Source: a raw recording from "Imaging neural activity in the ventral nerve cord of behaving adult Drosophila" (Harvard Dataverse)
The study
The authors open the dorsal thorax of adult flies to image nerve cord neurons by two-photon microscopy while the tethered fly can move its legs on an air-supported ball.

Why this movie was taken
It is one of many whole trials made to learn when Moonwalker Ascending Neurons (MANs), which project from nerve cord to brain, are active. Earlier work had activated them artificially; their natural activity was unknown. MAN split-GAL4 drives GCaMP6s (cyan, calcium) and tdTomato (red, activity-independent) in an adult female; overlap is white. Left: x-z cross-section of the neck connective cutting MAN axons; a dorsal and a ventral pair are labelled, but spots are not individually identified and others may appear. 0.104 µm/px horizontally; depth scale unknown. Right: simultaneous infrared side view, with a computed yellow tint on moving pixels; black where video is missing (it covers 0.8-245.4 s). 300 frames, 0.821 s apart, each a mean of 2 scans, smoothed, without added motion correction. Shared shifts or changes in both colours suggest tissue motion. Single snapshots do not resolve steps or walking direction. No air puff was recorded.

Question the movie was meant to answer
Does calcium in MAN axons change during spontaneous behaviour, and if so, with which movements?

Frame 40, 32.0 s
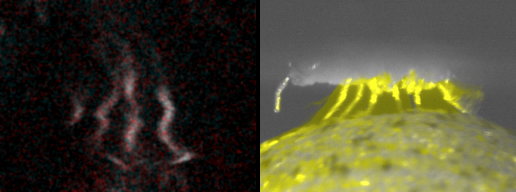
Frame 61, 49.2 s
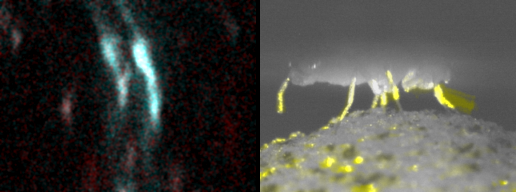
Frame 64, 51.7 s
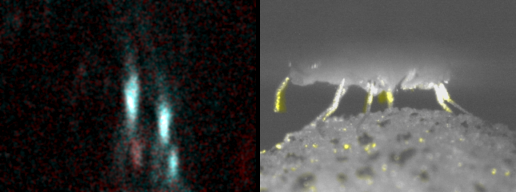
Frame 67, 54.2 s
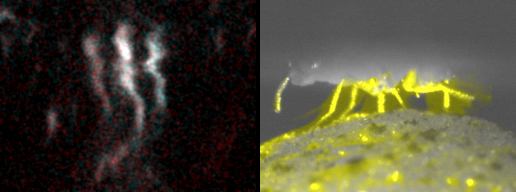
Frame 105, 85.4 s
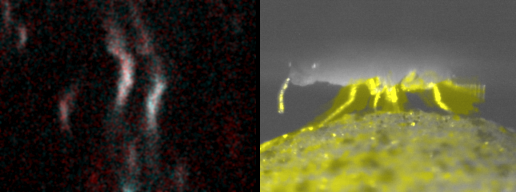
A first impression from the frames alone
MAN calcium is often highest when the legs work hard but the ball barely turns, and lowest when the ball turns fast. Seen: the pair is GCaMP6s-rich at 14.0, 49.2, 62.4 and 230.6 s, when the legs are flagged as moving but much of the ball is not. It is tdTomato-rich at 27.9, 41.9, 83.7 and 125.6 s, when legs and ball both move strongly. Exceptions exist: at 20.5 s calcium is high with a fast ball, at the end of a long bout. Inference: the axons may report leg effort that does not become smooth ball rotation (pushing, bracing, reversing, braking) rather than walking as such. This would reconcile firing only within walking bouts with the long lows inside them. In other work MANs respond to ball pushing, so the idea is plausible, but the mismatch itself has not been measured here. Slow sensor decay after a stop could produce part of the pattern.

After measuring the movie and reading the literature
Walking-fly neck axons: effort signal not shown
In four trials from three flies, calcium in these nerve-cord-to-brain axons rises more often while the ball turns partially than while it turns fast, but its level barely follows ball movement, and tests for wasted leg effort came out against that idea; pushing on the ball, already published for these cells, is a likely but untested cause.

First, what fails. The reader proposed that moonwalker ascending neurons report leg effort that does not turn the ball. The necessary test, whether leg motion beyond that predicted by ball motion raises calcium, came out against it: partial correlations -0.20, -0.06, +0.05 and -0.16 in four trials. Legs moving for long over a still ball gave no rises in three trials and 10% of 20 frames in the fourth. Force, walking direction and full-rate leg speed cannot be measured here, so isometric bracing is untested.

The observation is half right. The named frames contrast (percentiles 70-99 against 7-25), but they are selected: in two "high" frames most of the ball was moving. Calcium level barely follows ball motion among moving frames (rho -0.12, -0.05, 0.02, -0.08), and it is lowest at rest in 4 of 4 trials. Sensor decay near 2.3 s keeps axons bright after a stop.

Rising calcium is the fairer measure. Inside bouts, rises fall in 48 of 133 partial-motion frames and 71 of 495 fast-ball frames. The graded relation is about -0.3 in four trials from three flies and stable across masks and background choices. After correction for brightness, bout time and previous calcium it holds in three trials and is marginal in this movie (-0.18, p=0.05).

Counts against it matter. The rise-fraction difference is not significant in fly 5. Blur, a second speed proxy, agrees significantly in only 2 of 4. Event averages show no dip, fly 5 events favour fast frames, and leg-matched counts disagree between trials.

Could projection, averaging or excerpting produce it? Excerpting produced the impression about level. Averaging over 0.82 s merges pushes, stops and steps, and a tint summed over the frame cannot tell short fast rotation from slow rotation; the source's "rapid" rotations could therefore look partial here. Simulated calcium that is simply on during movement gives -0.18 in this movie, equal to its corrected effect, but only -0.05 to -0.08 in the others. Motion blur contributes here: red dims with a fast ball, and a control ratio shifts the opposite way.

The likeliest cause, inferred and not seen, is brief pushing blurred by decay. The source paper ties these events to six-leg push-down, and later work with pose tracking finds prominent pushing and backward-walking encoding, weaker for forward walking. What is left as new is only the graded within-bout relation, which needs the original ball velocities.

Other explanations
1. Leg effort not converted to rotation. Tests came out against it: leg motion at fixed ball motion versus rise, partial rho -0.20 (p=0.014), -0.06, +0.05, -0.16 (p=0.07), zero or wrong sign. The one positive result is fly 4 level, leg residual +0.13 (p=0.04). Leg-matched rise counts, low v high ball: 16/62 v 13/65, 17/85 v 12/87, 20/80 v 10/84 (p=0.04), 9/80 v 22/85 (p=0.02, opposite): inconsistent, so they neither support it nor support partial ball motion at fixed leg motion. Legs moving beyond 3 still-ball frames: rises 0/16, 0/4, 0/8, and 0.10 of 20 in fly 4. Tint is movement, not force, and such frames are often hind legs in the air, so isometric effort is untested. About 8%.
2. Slow decay after stops. Explains high level over a ball just stopped (main: -0.32 in the first two still frames, -2.17 later with legs moving). Not rises. Certain contributor to the level.
3. Bout structure: constant drive whenever moving, with decay, gives simulated rho -0.18, -0.05, -0.06, -0.08. In main that equals the corrected effect, so main alone cannot exclude it; elsewhere it is too small. About 10%.
4. Motion blur or masking. Red dims with a fast ball in main (level -0.36; rise in red -0.32) and the lateral control ratio there changes significantly the opposite way (+0.23, p=0.007), showing that motion alone can move a ratio. In the other three the red and control changes are not significant. About 12% for the whole effect.
5. Backward walking or turning: untestable here, about 15%.

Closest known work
Nearest: PMC6197219 (opened). Same collection and neurons; same = events tied to pushing on the ball; differs = real velocities, rapid rotations, no leg-versus-ball mismatch in the passages read. PMC10076225 (opened by passages): MANs encode pushing and backward walking prominently, forward walking more weakly, and pushing often co-occurs with forward walking; this covers most of the finding, with pose tracking; differs = no graded within-bout test in the passages read. PMC11446846 (opened by passages): BRK ascending neurons arrest walking and stiffen leg joints; another cell type. PMC12222017 (opened by passages): no MAN hit. Left as new: only the graded within-bout relation of calcium rise to a tint proxy, in 3 flies.

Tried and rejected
Raw calcium level v ball motion: no consistent relation. Tinted pixel fraction saturates, so graded depth was used. Leg residual: zero or negative in most tests, +0.13 for the fly 4 level. In main, leg motion predicts (lower) rise somewhat better than ball motion: R2 0.150 v 0.102, so the ball is not clearly the relevant variable there. Event-triggered ball average: no dip. Slowing v rise: -0.12, 0.04, 0.02, -0.16, no consistent braking signal. Blur proxy: 2 of 4. Measurement checks: known high and low frames rank correctly, and simulated ball-driven calcium is recovered at 0.53-0.75. Many tests were run, p values are uncorrected, frames are not independent, and the rise threshold and ball cut-offs were my choices. Could not be run: ball rotation and leg-tip speed at full rate, walking direction, force, push identification.

